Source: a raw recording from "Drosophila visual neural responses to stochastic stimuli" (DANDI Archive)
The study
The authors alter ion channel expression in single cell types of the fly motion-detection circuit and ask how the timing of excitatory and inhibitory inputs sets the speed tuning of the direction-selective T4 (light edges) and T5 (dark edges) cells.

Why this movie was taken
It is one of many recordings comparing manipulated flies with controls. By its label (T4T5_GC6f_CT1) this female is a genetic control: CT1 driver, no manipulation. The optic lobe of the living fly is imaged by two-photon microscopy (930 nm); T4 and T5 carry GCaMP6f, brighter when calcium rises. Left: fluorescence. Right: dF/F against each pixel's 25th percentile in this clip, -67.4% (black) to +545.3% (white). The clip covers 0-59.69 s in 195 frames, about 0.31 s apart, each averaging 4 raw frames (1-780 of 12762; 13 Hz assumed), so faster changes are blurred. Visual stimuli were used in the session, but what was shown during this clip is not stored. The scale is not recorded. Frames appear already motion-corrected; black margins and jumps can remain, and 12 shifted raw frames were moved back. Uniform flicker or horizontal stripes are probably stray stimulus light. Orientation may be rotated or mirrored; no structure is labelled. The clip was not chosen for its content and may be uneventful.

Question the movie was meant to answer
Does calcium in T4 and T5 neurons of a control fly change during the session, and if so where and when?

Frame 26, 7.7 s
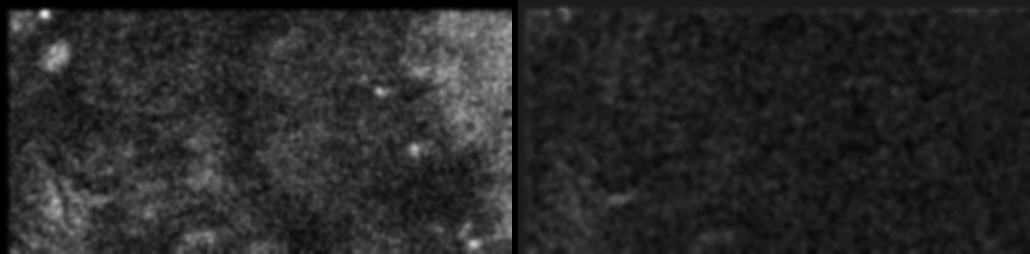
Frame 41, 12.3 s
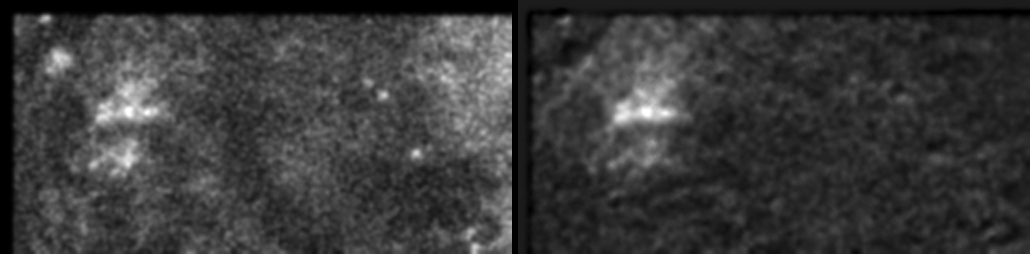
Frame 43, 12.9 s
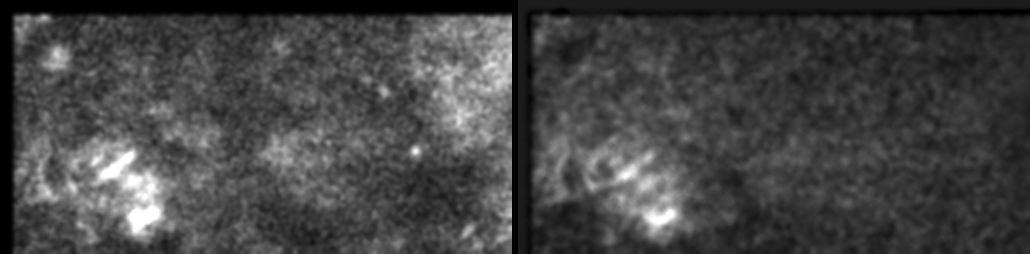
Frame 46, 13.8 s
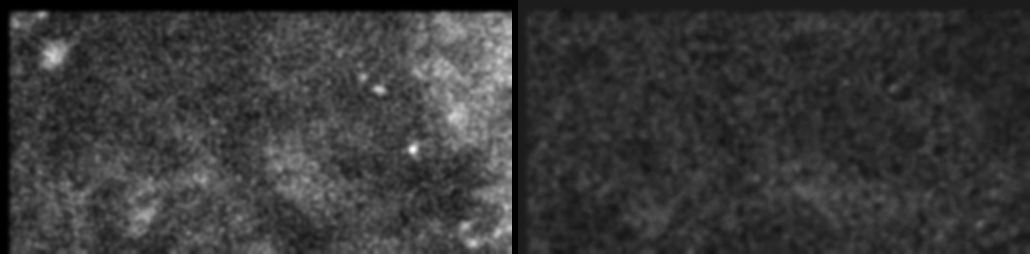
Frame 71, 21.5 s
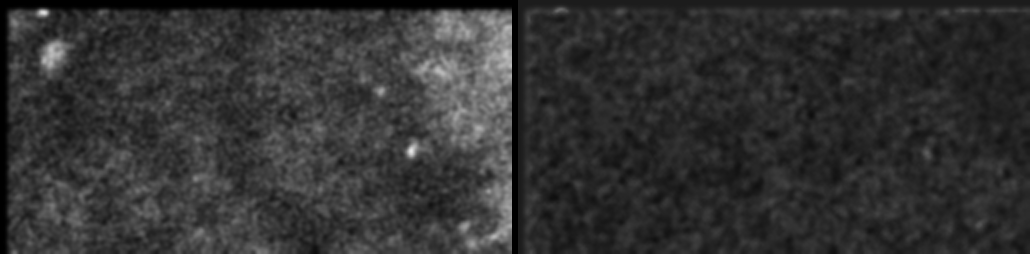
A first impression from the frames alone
The episodes fit one roughly 12 s stimulus clock with direction-dependent latency, which would explain why episode 4 seems to precede its light change. Seen: the background begins to change near 7.5, 20, 32 and 56 s, spaced about 12 s with one slot missing near 44 s. The strip responses peak near 12.6-12.9, 25.2, 34.2-34.5 and 46.2-46.5 s. Episodes 1 and 2 therefore follow their light change by about 5 s, and episode 3 by a little over 2 s. If episode 4 began in the missing slot near 44 s, its latency would match episode 3, which travels the same way. Inference: an edge crosses the screen at one speed, and latency reports where these cells look, so opposite directions give complementary delays. The visible dimming near 47 s would then be late because stray light from some parts of the screen reaches the detector poorly. If so, the notes' 'calcium leads the light' puzzle is stimulus geometry, not anticipation or spontaneous firing.

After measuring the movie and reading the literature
Calcium sweeps fit a hidden 12-second stimulus clock
In this control fly, waves of calcium in motion-detecting neurons fit sweeps of light and dark starting about every 12.2 seconds, a schedule whose background light is shared by five other flies, so the wave that seemed to come before its light change probably followed a sweep that had already begun.

T4 and T5 cells respond when a light or dark edge crosses their small patch of visual field. Neighbouring cells look at neighbouring places, so an edge crossing a screen should send a calcium wave across the tissue, and an opposite edge should reverse it. Can this explain why the fourth wave in a control fly seemed to come before its light change?

Probably, with one gap to state first. The stimulus log and raw frames were unavailable, and in this fly the predicted change near 44 s is not convincingly visible. It is clear in two of five other flies; one more shows a fall confounded by lost image rows.

In the main movie the waves fall at 12.7, 24.9, 34.6 and 46.6 s. The first two travel down the image and the next two up. Within patches, the second follows the first by 12.24 s and the fourth follows the third by 12.20 s, and widening the search windows does not change this. On one clock the delays are 5.3, 5.4, 2.9 and 2.7 s.

All six flies share the background schedule. Waves one and three run in opposite order in six of six flies, or five of six with wide windows. The first 12 s interval survives wide windows in four of six flies and the second in three of six. A held-out test, asking when activity after 55.8 s occurred before, gave 48.0-48.9 s as best in five of six. This fits a four-sweep cycle.

Several results went the other way. Spatial shift tests of the reversal were beyond chance in only two flies. In three flies the second wave is compressed in time relative to the first (slope 0.35-0.41), unexplained. One fly fails most interval tests, and another has activity off the schedule. The excerpt holds barely more than one cycle.

Seen: timing, spacing and reversal. Untested: that the sweeps are edges, their axis and speed, retinotopy as the cause, and why the dimming looks late, whether from poor light collection or masking by calcium. Four-frame averaging limits timing to 0.31 s but cannot create these intervals.

The mechanism is ordinary. PMC8769539 already used T4/T5 edge responses, with a delay correction, to locate receptive fields. The source paper could not be opened. What remains is an interpretation of these files: the evidence favours a stimulus-driven fourth wave over an anticipatory or spontaneous one.

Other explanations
1. Spontaneous or anticipatory activity in episode 4 (about 5%). For: in the main movie alone calcium at 46.2 s precedes a convincing fall in background. Against: other5 and other6 already dim at 44.5-45.2 s, the schedule is shared by six flies, and episode 4 falls 12.2 s after episode 3 in the same blocks in main.

2. Full-field brightness ramps with intrinsic propagation or differing thresholds (about 4%). For: background is a global signal; episode 2-on-1 slopes below 1 in three flies. Against: the wave reverses between the two brightening sweeps (episode 1 versus 3) in 6 of 6 flies in chosen windows, 5 of 6 in wide ones.

3. Sweeps on unrelated axes (about 3%). For: one imaging plane shows a limited projection; other3's slope is -1.51. Against: near-constant sums and slopes of -0.82 to -1.14 in the other five.

4. Averaging, projection, excerpting or registration (below 1% for the main pattern). Averaging four frames limits timing to 0.31 s and blurs travel, but cannot make a 12 s interval or reverse order. dF/F against a percentile changes amplitude, not peak time; I also recomputed from the fluorescence panel. Stray-light subtraction could shift weak peaks. Lost rows (frames 114-116) spoil background estimates at 34.8-35.4 s and could distort the late part of episode 3. A 59.7 s excerpt holds barely one cycle, so periodicity rests on about 1.2 cycles.

5. Why main-movie dimming looks late: poor stray-light collection or masking by calcium. Not separated.

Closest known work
Nearest: PMC8769539 (opened). T4/T5 axons with GCaMP6f in the lobula plate, ON and OFF edges at 20 deg/s in four or eight directions; receptive-field centres back-projected from responses to eight directions after a 9.6 deg delay correction. Same: response timing to edges from different directions reports where the cell looks. Differs: stimulus known there; here the schedule is inferred from unlabelled recordings. Left as new: only that inference for these files.

PMC5582866 (opened): T4 and T5 respond to ON and OFF edges with high direction selectivity per layer. Differs: no shared-clock or latency-sum test in the passages read.

PMC5047565 (opened): direction-dependent topographic activity maps of T4/T5 terminals. Differs: gratings, response regions rather than edge timing.

PMC8371135 and PMC13211874 (opened): related circuit work; nothing closer in the passages read.

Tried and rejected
Sweep direction from background ramp shape: same and reversed fits equally good (averaged RMS about 0.02-0.05), not used. The 44 s dimming in main alone: inconclusive, also in the top rows, -5% to -6% with 53-61% of blocks lower. Lowest-activity blocks as pure stray light: contaminated by calcium and lost rows. Circular-shift tests: underpowered in most flies. Wide-window intervals failed in other2 (all pairs) and other3 (all but episodes 1 versus 3). Episode 3-to-4 in other3 (10.73 s) and other4 (12.59 s): not counted; other3 has activity at 42-45 s off the schedule. Dimming near 44 s in other4: absent; in other2: confounded.

